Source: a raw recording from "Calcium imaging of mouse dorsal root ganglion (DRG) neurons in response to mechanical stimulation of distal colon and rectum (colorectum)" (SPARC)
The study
The authors image dorsal root ganglia (DRGs) ex vivo, still connected to the colorectum, to characterize colorectal afferents' sensitivity to osmotic and inflammatory stimuli and map them across thoracolumbar and lumbosacral DRGs. Mechanical stimuli (distension, mucosal shear) came first.

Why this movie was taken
One of many recordings testing mechanical responses ganglion by ganglion. It shows the T12 DRG of a female mouse, 19.5 weeks, zymosan group (treatment not detailed). The stimulus, inferred from the file name, is probably graded distension (15 to 60 mmHg); onset times are not recorded. VGLUT2 sensory neurons express GCaMP6f (brighter when calcium rises); only a small share of a ganglion's neurons serve the colon. Widefield. Top: fluorescence, reduced in size. Bottom: aligned field, each spot's rise over baseline relative to its surroundings (black none, white 4%), lightly smoothed in space and time; whole-field changes are hidden, and movement, focus shifts or debris can light up. 175 frames, about 0.2 s apart, about 35 s (timing from this mouse's other recordings); one frame in 12 kept, so brief events can be missed. Scale unknown.

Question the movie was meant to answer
Do any neurons in this ganglion change calcium during the stimulus, and if so which and when?

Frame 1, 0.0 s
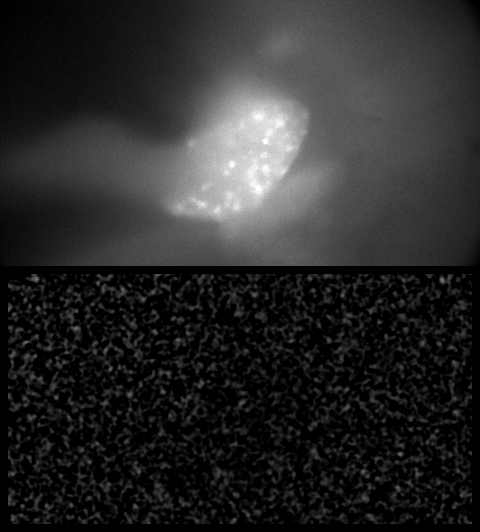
The T12 ganglion houses the cell bodies of sensory neurons whose single axon splits, one branch running to the periphery and the other to the spinal cord. A few of them probably reach the colorectum through the splanchnic nerves. When the gut wall stretches, mechanically gated channels in the endings depolarize them, and spikes travel toward the cord. As known from other work, spikes that invade the soma open voltage-gated calcium channels there, and calcium binding makes GCaMP6f brighter, so a responding neuron should brighten quickly and fade over a second or more. Distension, if that is the stimulus, asks which somata receive such spikes.

At present the ganglion appears quiet. Dozens of VGLUT2 neurons stand out as bright spots, densest along one long margin and at one tapered end, over a haze from deeper, out-of-focus cells; a dim trunk joining the ganglion is probably nerve or root. Steady brightness reflects GCaMP6f expression, resting calcium and depth in focus, so a bright soma is not necessarily an active one. The change map carries only fine speckle, weaker over the ganglion than around it because bright tissue has less relative noise, so no neuron yet rises above its baseline. Whether the stimulus has begun is unknown.

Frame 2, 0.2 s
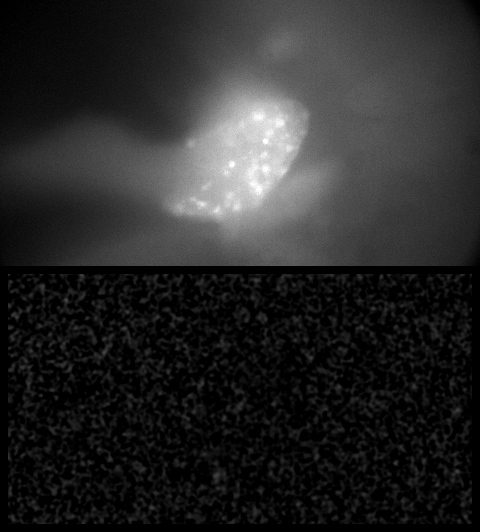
The ganglion remains quiet: none of its VGLUT2 neurons raises GCaMP6f clearly above baseline over this fifth of a second, and the same somata keep their relative brightness. GCaMP6f can begin to brighten within this time after a burst of spikes, so a strong volley reaching these somata should have started to show. A few isolated spikes could still be lost in the noise.

One very faint patch lies at the ganglion's lower margin, near the bright somata toward the tapered end. It is barely above the speckle, and comparably weak patches appear outside the ganglion, where there are no cell bodies. It is therefore not yet a response, and a slight tissue or focus shift at this bright edge could produce it. The speckle is weaker overall, probably from the temporal smoothing rather than from calcium falling. The colorectal afferents here, if any, may not have been stimulated yet.

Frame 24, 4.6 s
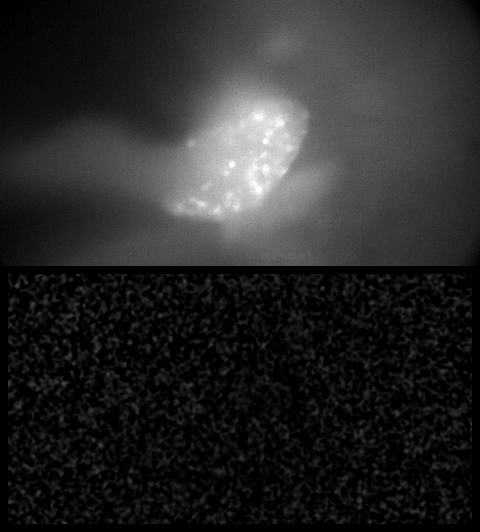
The ganglion stays silent through these four seconds: no VGLUT2 soma rises above its baseline, and the bright neurons along the long margin and at the tapered end keep their relative brightness. The faint patch at the lower margin was gone within about 0.8 s and did not return. That fits noise or a slight tissue shift better than a volley of spikes, though a very small calcium transient cannot be ruled out.

The silence also says something about resting activity. In other preparations, most DRG somata fire little unless their endings are driven, and these neurons show no detectable bursts of their own, even in a zymosan-group animal. Sparse single spikes could still fall below the noise, and steady firing would be absorbed into the baseline. Either the stimulus has not yet begun, or any stretch so far is too weak to recruit neurons visible here; the frames cannot distinguish these.

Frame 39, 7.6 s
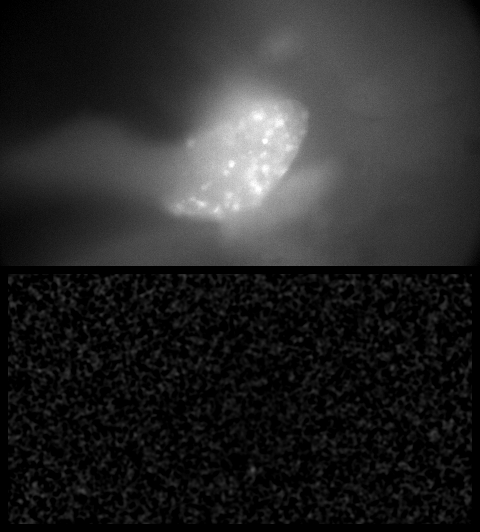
Most of the ganglion stays at rest over these three seconds: the VGLUT2 somata keep their relative brightness, and no group of neurons has been recruited.

One small site is probably changing. A faint, compact spot at the ganglion's lower margin, on the flank of a resting bright soma, builds from about 6 s and is clearest now. It holds its place while the speckle reshuffles, and its fluorescence has risen by roughly 1% relative to its surroundings. That would fit a small calcium rise in a single neuron, perhaps from a low rate of spikes invading its soma, and such a sparse response would fit the small share of ganglion neurons that serve the colon.

The gradual build-up over a second or more is slower than a strong volley would give. The ganglion has not moved, so a tissue shift is an unlikely cause, but material drifting over the margin could look similar. How long it lasts and how it fades would help to tell these apart.

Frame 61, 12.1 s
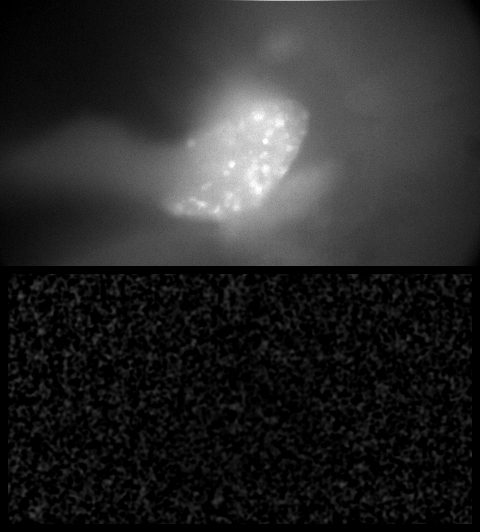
One site at the ganglion's lower margin holds a weak rise for several seconds and then lets it go. The candidate spot stays up, even slightly stronger, to about 9.3 s at roughly 1.3% above baseline, falls to about half by 10.3 s, and is no more than a trace by 12.1 s. A single brief burst would have faded within a second or two, so if this is calcium, the neuron probably fired at a low rate for a few seconds and then cleared the calcium slowly.

The spot stays compact and fixed, and the ganglion does not shift during this time, so chance noise and tissue movement explain it poorly. Debris that drifted in and out remains possible, because the rise is small and its start and end are gradual.

The other VGLUT2 somata keep their relative brightness. Whether stretch drove this rise is unknown; spontaneous firing would look the same.

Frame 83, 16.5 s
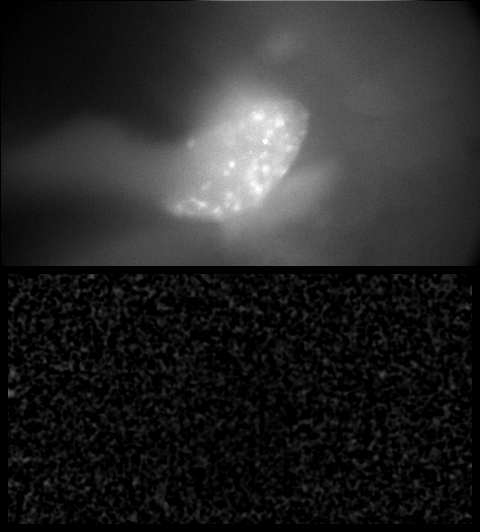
The ganglion settles into silence over these four seconds. The last trace of the weak rise at the lower margin is gone by about 13.5 s, completing a slow, gradual fall, and no other VGLUT2 soma rises above its baseline.

The silence is fairly informative, because the speckle is weakest over the ganglion, where bright tissue has less relative noise. A clear GCaMP6f rise in an in-focus soma should therefore stand out, although one or two spikes or a deep, blurred cell could still escape.

From about 15.6 s the whole ganglion sits slightly displaced, by roughly a seventh of a soma's width, and faint patches at the field's edge at 16.5 s, far from any cell body, go with that shift. The somata stay equally sharp, so they have not left focus. A pull from the gut through its nerves could move the ganglion this way, but the displacement alone does not establish that distension has begun.

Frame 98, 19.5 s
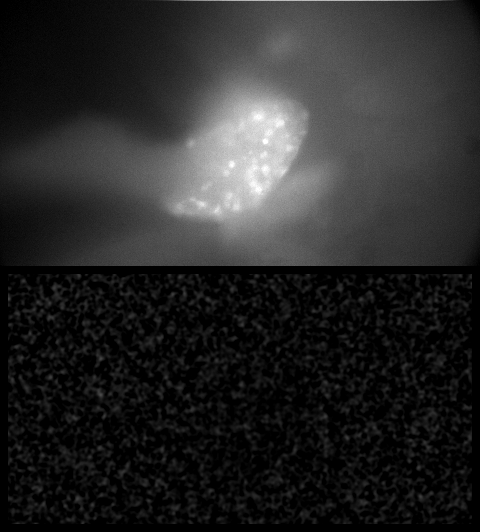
The ganglion's neurons remain at rest for three more seconds. No VGLUT2 soma rises above its baseline, and the lower margin, where the weak rise occurred earlier, shows nothing. The small displacement of the tissue ends abruptly at about 18.0 s, and the faint patches at the field's edge were gone by 16.9 s; neither brought a calcium change in any cell.

An abrupt return is what a gut relaxing from a stretch could cause, though bath flow or handling could do the same. If distension is under way, any colorectal neurons in focus may have thresholds above the present pressure. In other work, a large class of splanchnic afferents responds only to noxious stretch, above about 40 mmHg, and about a third of mouse splanchnic afferents are mechanically insensitive [PMC6288476]. It is equally possible that no colorectal soma is in focus; the silence cannot separate these.

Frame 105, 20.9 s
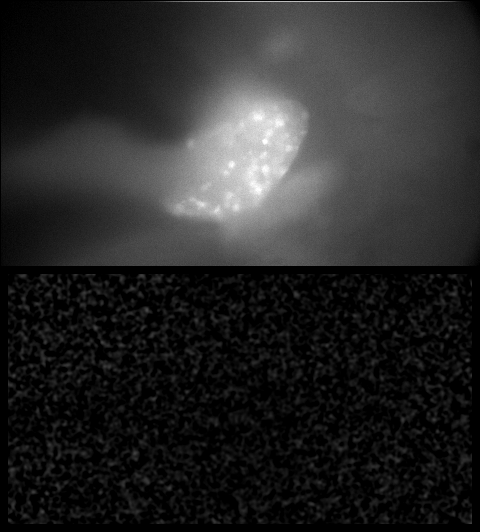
The ganglion is probably being tugged by the gut, yet no neuron answers. From about 19.8 s the tissue is displaced again, slightly further than before by 20.8 s. A second distension recording of this same ganglion shifts at nearly the same moment, and a shear-flow recording does not, so the pull probably marks a pressure step in the colon rather than drift. No pressure trace confirms this.

During this onset no VGLUT2 soma gains GCaMP6f signal above its baseline, and the change map over the ganglion holds only speckle that reshuffles from frame to frame. A rapidly adapting ending fires mainly while stretch is changing, and a burst of its spikes should leave a soma GCaMP6f transient lasting much of a second, which would span several of these frames. None appears, so neither a brief volley nor the start of a maintained one reached an in-focus soma strongly enough to detect.

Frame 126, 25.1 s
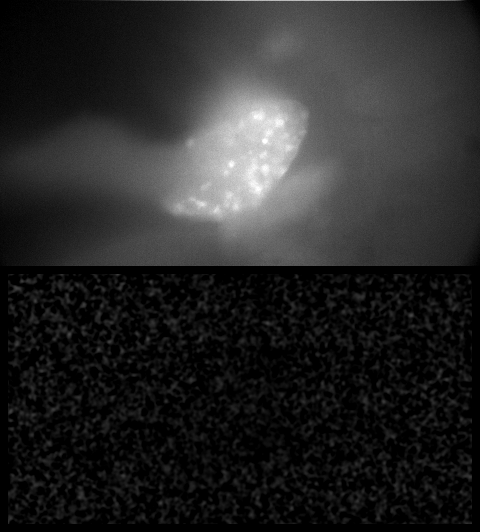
The ganglion stays silent while it is probably being pulled. The tissue remains displaced until about 24.5 s and then snaps back, a stay of nearly five seconds that fits one step of a graded distension; in a similar preparation from other work each pressure step lasted 5 s [PMC6513768]. No VGLUT2 soma shows a lasting rise, either during the pull or at its release. A very faint arc in the paler interior around 22 to 24 s appears only while the tissue is displaced, so it is probably a fixed mark on the optics showing through rather than a cell.

The silence bears on the zymosan group. In other work, zymosan-treated mice have fewer mechanically insensitive colorectal afferents and more high-threshold ones [PMC6288476]. If that happened to neurons in focus here, stretch should recruit them more readily, yet none shows a detectable rise. This is not evidence against sensitization: the treatment is not detailed, and T12 may supply few colorectal neurons to this focal plane. A response confined to deep cells, or a few spikes in one soma, could still be hidden.

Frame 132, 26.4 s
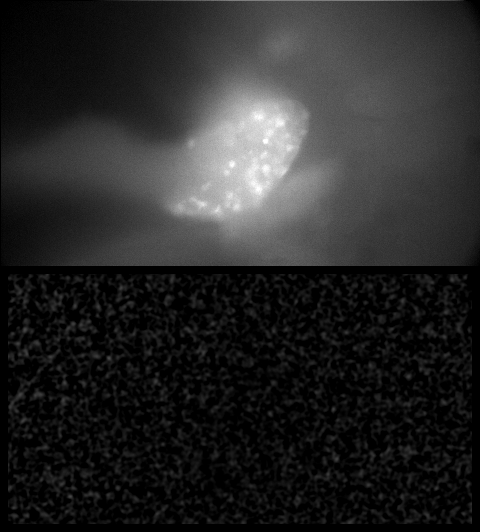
The ganglion stays at rest for another 1.3 s: no VGLUT2 soma gains GCaMP6f signal over its baseline. At about 26.2 s the tissue is displaced once more, with all somata moving together and keeping their relative brightness. Calcium entry after a spike volley should single out particular cells, so this is movement, not firing. The other distension recording of this ganglion shifts at the same moment, so a further pressure step probably begins here and tugs the ganglion through its nerves.

The strongest flicker again lies beside the ganglion, over the dim trunk and the dark space around it. If the trunk is nerve, its axons could carry spikes with little visible calcium change, but this flicker reshuffles from frame to frame and follows no fibre path, so it is noise, not conduction toward the cord.

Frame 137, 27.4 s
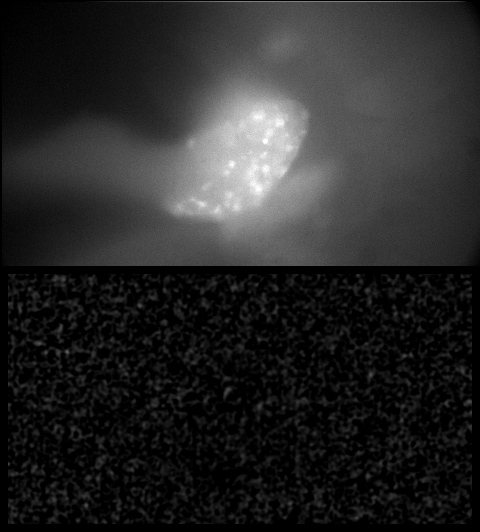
The ganglion's neurons stay at rest while the tissue is held displaced, probably by a stretched gut. No VGLUT2 soma rises above its baseline in the first second of this pull, so the probable pressure step has not recruited a visible neuron so far.

A faint mark appears in the paler interior at about 26.6 s and holds its place through 27.4 s, but it is a thin crescent beside a darker patch rather than a filled or ringed soma. It appears just as the ganglion moves, and arcs show at the same places in the field in the other distension recording of this ganglion. It is therefore probably dust on the optics, which stays still while the tissue slides beneath it, and its persistence says how long the pull lasts rather than how long a cell fires. A weak rise in a deep, blurred neuron beneath it cannot be fully excluded.

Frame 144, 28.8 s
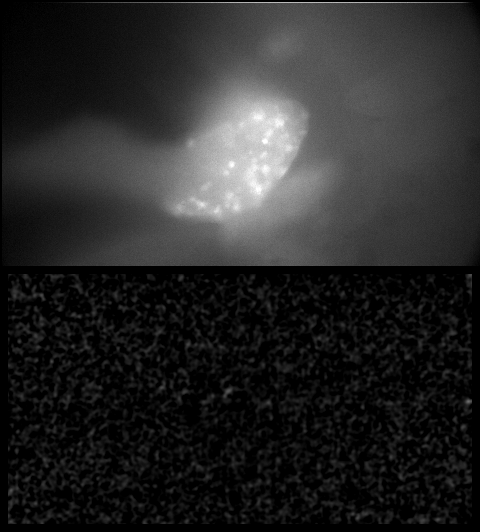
The ganglion is pulled further, and still no neuron responds. The displacement grows at about 28.0 s to nearly twice its earlier size, about two sevenths of a soma's width along each direction of the shift, and it holds to 28.8 s. This second advance probably reflects the colon yielding or contracting under pressure, although the movie cannot show that.

The arc in the paler interior strengthens with the movement, and fainter arcs join it. They stay open and one-sided, none outlines a soma, and they lie at fixed positions in the field, so they still fit dust on the optics better than calcium entry around a nucleus.

No VGLUT2 soma rises above baseline. A slowly adapting afferent in focus should by now have built up a steady GCaMP6f signal over more than two seconds of pull, so any such cell is absent, below threshold or out of focus.

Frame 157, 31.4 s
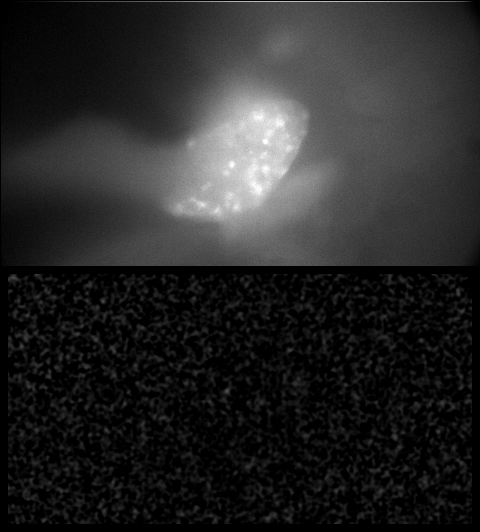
The ganglion's neurons stay quiet through the largest pull and its release. The tissue remains maximally displaced until about 30.8 s and begins to return at 31.0 s, as the other distension recording of this ganglion also does; the pull lasted nearly five seconds, as a pressure step might.

The arcs in the paler interior are strongest from about 29 to 31 s, and others show nearer the long margin. All remain open and one-sided, and they fade together as the tissue slides back, leaving only a weak speck by 31.4 s. Marks that follow the movement this closely are probably dust on the optics. A neuron firing for over four seconds would have filled its cytoplasm with GCaMP6f signal that cleared gradually after the stimulus, and none does so here.

If this was the strongest step of a graded distension, as its size suggests, no in-focus soma responded clearly to it. A weak response in one deep cell cannot be excluded.

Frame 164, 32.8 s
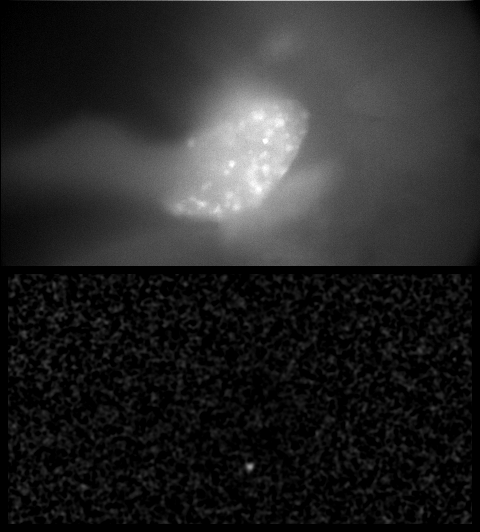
One neuron at the ganglion's lower margin is probably taking up calcium, the strongest local change so far. A weak trace is present from about 31.6 to 32.2 s, then the spot jumps between 32.2 and 32.6 s and is stronger still at 32.8 s, some 3% above baseline relative to its surroundings. That quick, local rise fits GCaMP6f reporting a burst of spikes that invades one soma and opens its calcium channels. The spot is filled and about soma-sized. Larger displacements of the tissue did not light it, so movement explains it poorly.

The rise comes more than a second after the ganglion began returning from its largest pull. If that return marks release of the colon, this neuron is firing after stretch rather than during it: a delayed or off response, perhaps to gut contraction, or spontaneous firing.

Its centre lies less than half a soma's width from the weak rise of 6 to 10 s. The offset is small but consistent, so the two may come from overlapping neighbours rather than one neuron. Drifting debris remains possible, and decay in place would support calcium. All other somata stay at rest.

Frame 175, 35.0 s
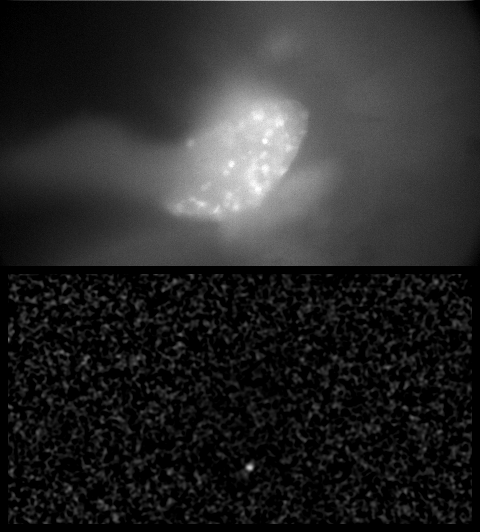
One neuron at the ganglion's lower margin probably keeps firing through the last two seconds. Its spot stays compact and fixed, holds near 3.5% above baseline until about 34.0 s, then climbs again to about 4.5% from 34.2 s. The second climb begins before the speckle strengthens at the very end, so it is probably a real further rise: a new burst of spikes added to calcium not yet cleared. Repeated firing therefore explains the signal better than one burst followed by slow clearance alone.

The other VGLUT2 somata show no rise. The absence of decay is not unusual, since somata in another distension recording from this study, of an S1 ganglion, rise within half a second, can stay up for two to three seconds and take two or more to fade.

The recording stops before any decay, so debris that settled there remains possible, though two separate steps make it less likely. The ganglion is no longer pulled, so if the colon has been released, this firing outlasts or follows the stretch. The best answer is one likely responder, rising steeply from about 32.4 s, with its link to colorectal stretch unproven.

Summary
The T12 ganglion holds sensory neuron somata whose axons run to the periphery and the spinal cord. Spikes from a stretched gut would open calcium channels in the few somata serving the colon, and GCaMP6f would brighten there. For most of the 35 s nearly all visible VGLUT2 neurons stayed at rest, keeping their relative brightness. A weak, compact rise of about 1.3% at the lower margin built from about 6 s, held to about 9.3 s and faded by about 13.5 s; it may be low-rate firing in one neuron.

The whole ganglion was displaced at about 15.6 to 18.0, 19.8 to 24.5 and 26.2 to 31.0 s. A second distension recording of this ganglion shifted at nearly the same times and a shear recording did not, so these probably mark pressure steps tugging the tissue. No soma responded clearly during them. Crescent-shaped marks in the paler interior (about 26.6 to 31 s) followed the displacement and appear at the same places in the other recording, so they are probably dust on the optics.

From about 32.4 s, one compact, soma-sized spot rose steeply at the lower margin to about 3.5%, held, and climbed again to about 4.5% from 34.2 s. One neuron there probably took up calcium, most simply through repeated firing.

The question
The movie answers this partly. One neuron at the lower margin probably raised its calcium, steeply from about 32.4 s, clear by 32.6 s and still raised at 35.0 s. A weaker rise within half a soma's width of it, at about 6 to 10 s, is a less certain second event. Frames at 0.0, 12.1 and 20.9 s show no clear spot. No other visible soma responded convincingly, though deep cells, single spikes and shared changes could be missed. The main rise is measurable in the unprocessed fluorescence but never decays on film, so settled debris remains possible. It began more than a second after the last displacement started to reverse, so the movie does not show that stretch caused it; it may be a delayed or off response, or spontaneous.

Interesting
1. The two rises at the lower margin lie about three tenths to half a soma's width apart, each fixed in place. They may be overlapping neighbours, or one neuron firing weakly and then strongly. Spacing the displacements backward would put a weaker pressure step at about 7 to 11.5 s, overlapping the early rise, but that rise began sooner and the larger steps evoked nothing, which argues against stretch. Confidence is low. Tracing this site at full frame rate and finer focus, aligned to a pressure record and repeated trials, would test it.

2. The late rise came in two steps with no decay for over two seconds. This fits repeated firing after the probable release of the colon, as an off response or a contraction of the gut could produce. Confidence in the two steps is moderate, in the cause low. Longer recordings through deflation, with gut muscle relaxed, would separate these, and blocking nerve conduction would show whether spikes are needed.

3. The ganglion's displacement repeats in two distension recordings and is absent with shear flow. It probably reports the pressure steps, which are otherwise undated. Confidence is moderate. Correlating ganglion displacement with colon pressure would test it, and could date the stimulus in other recordings.

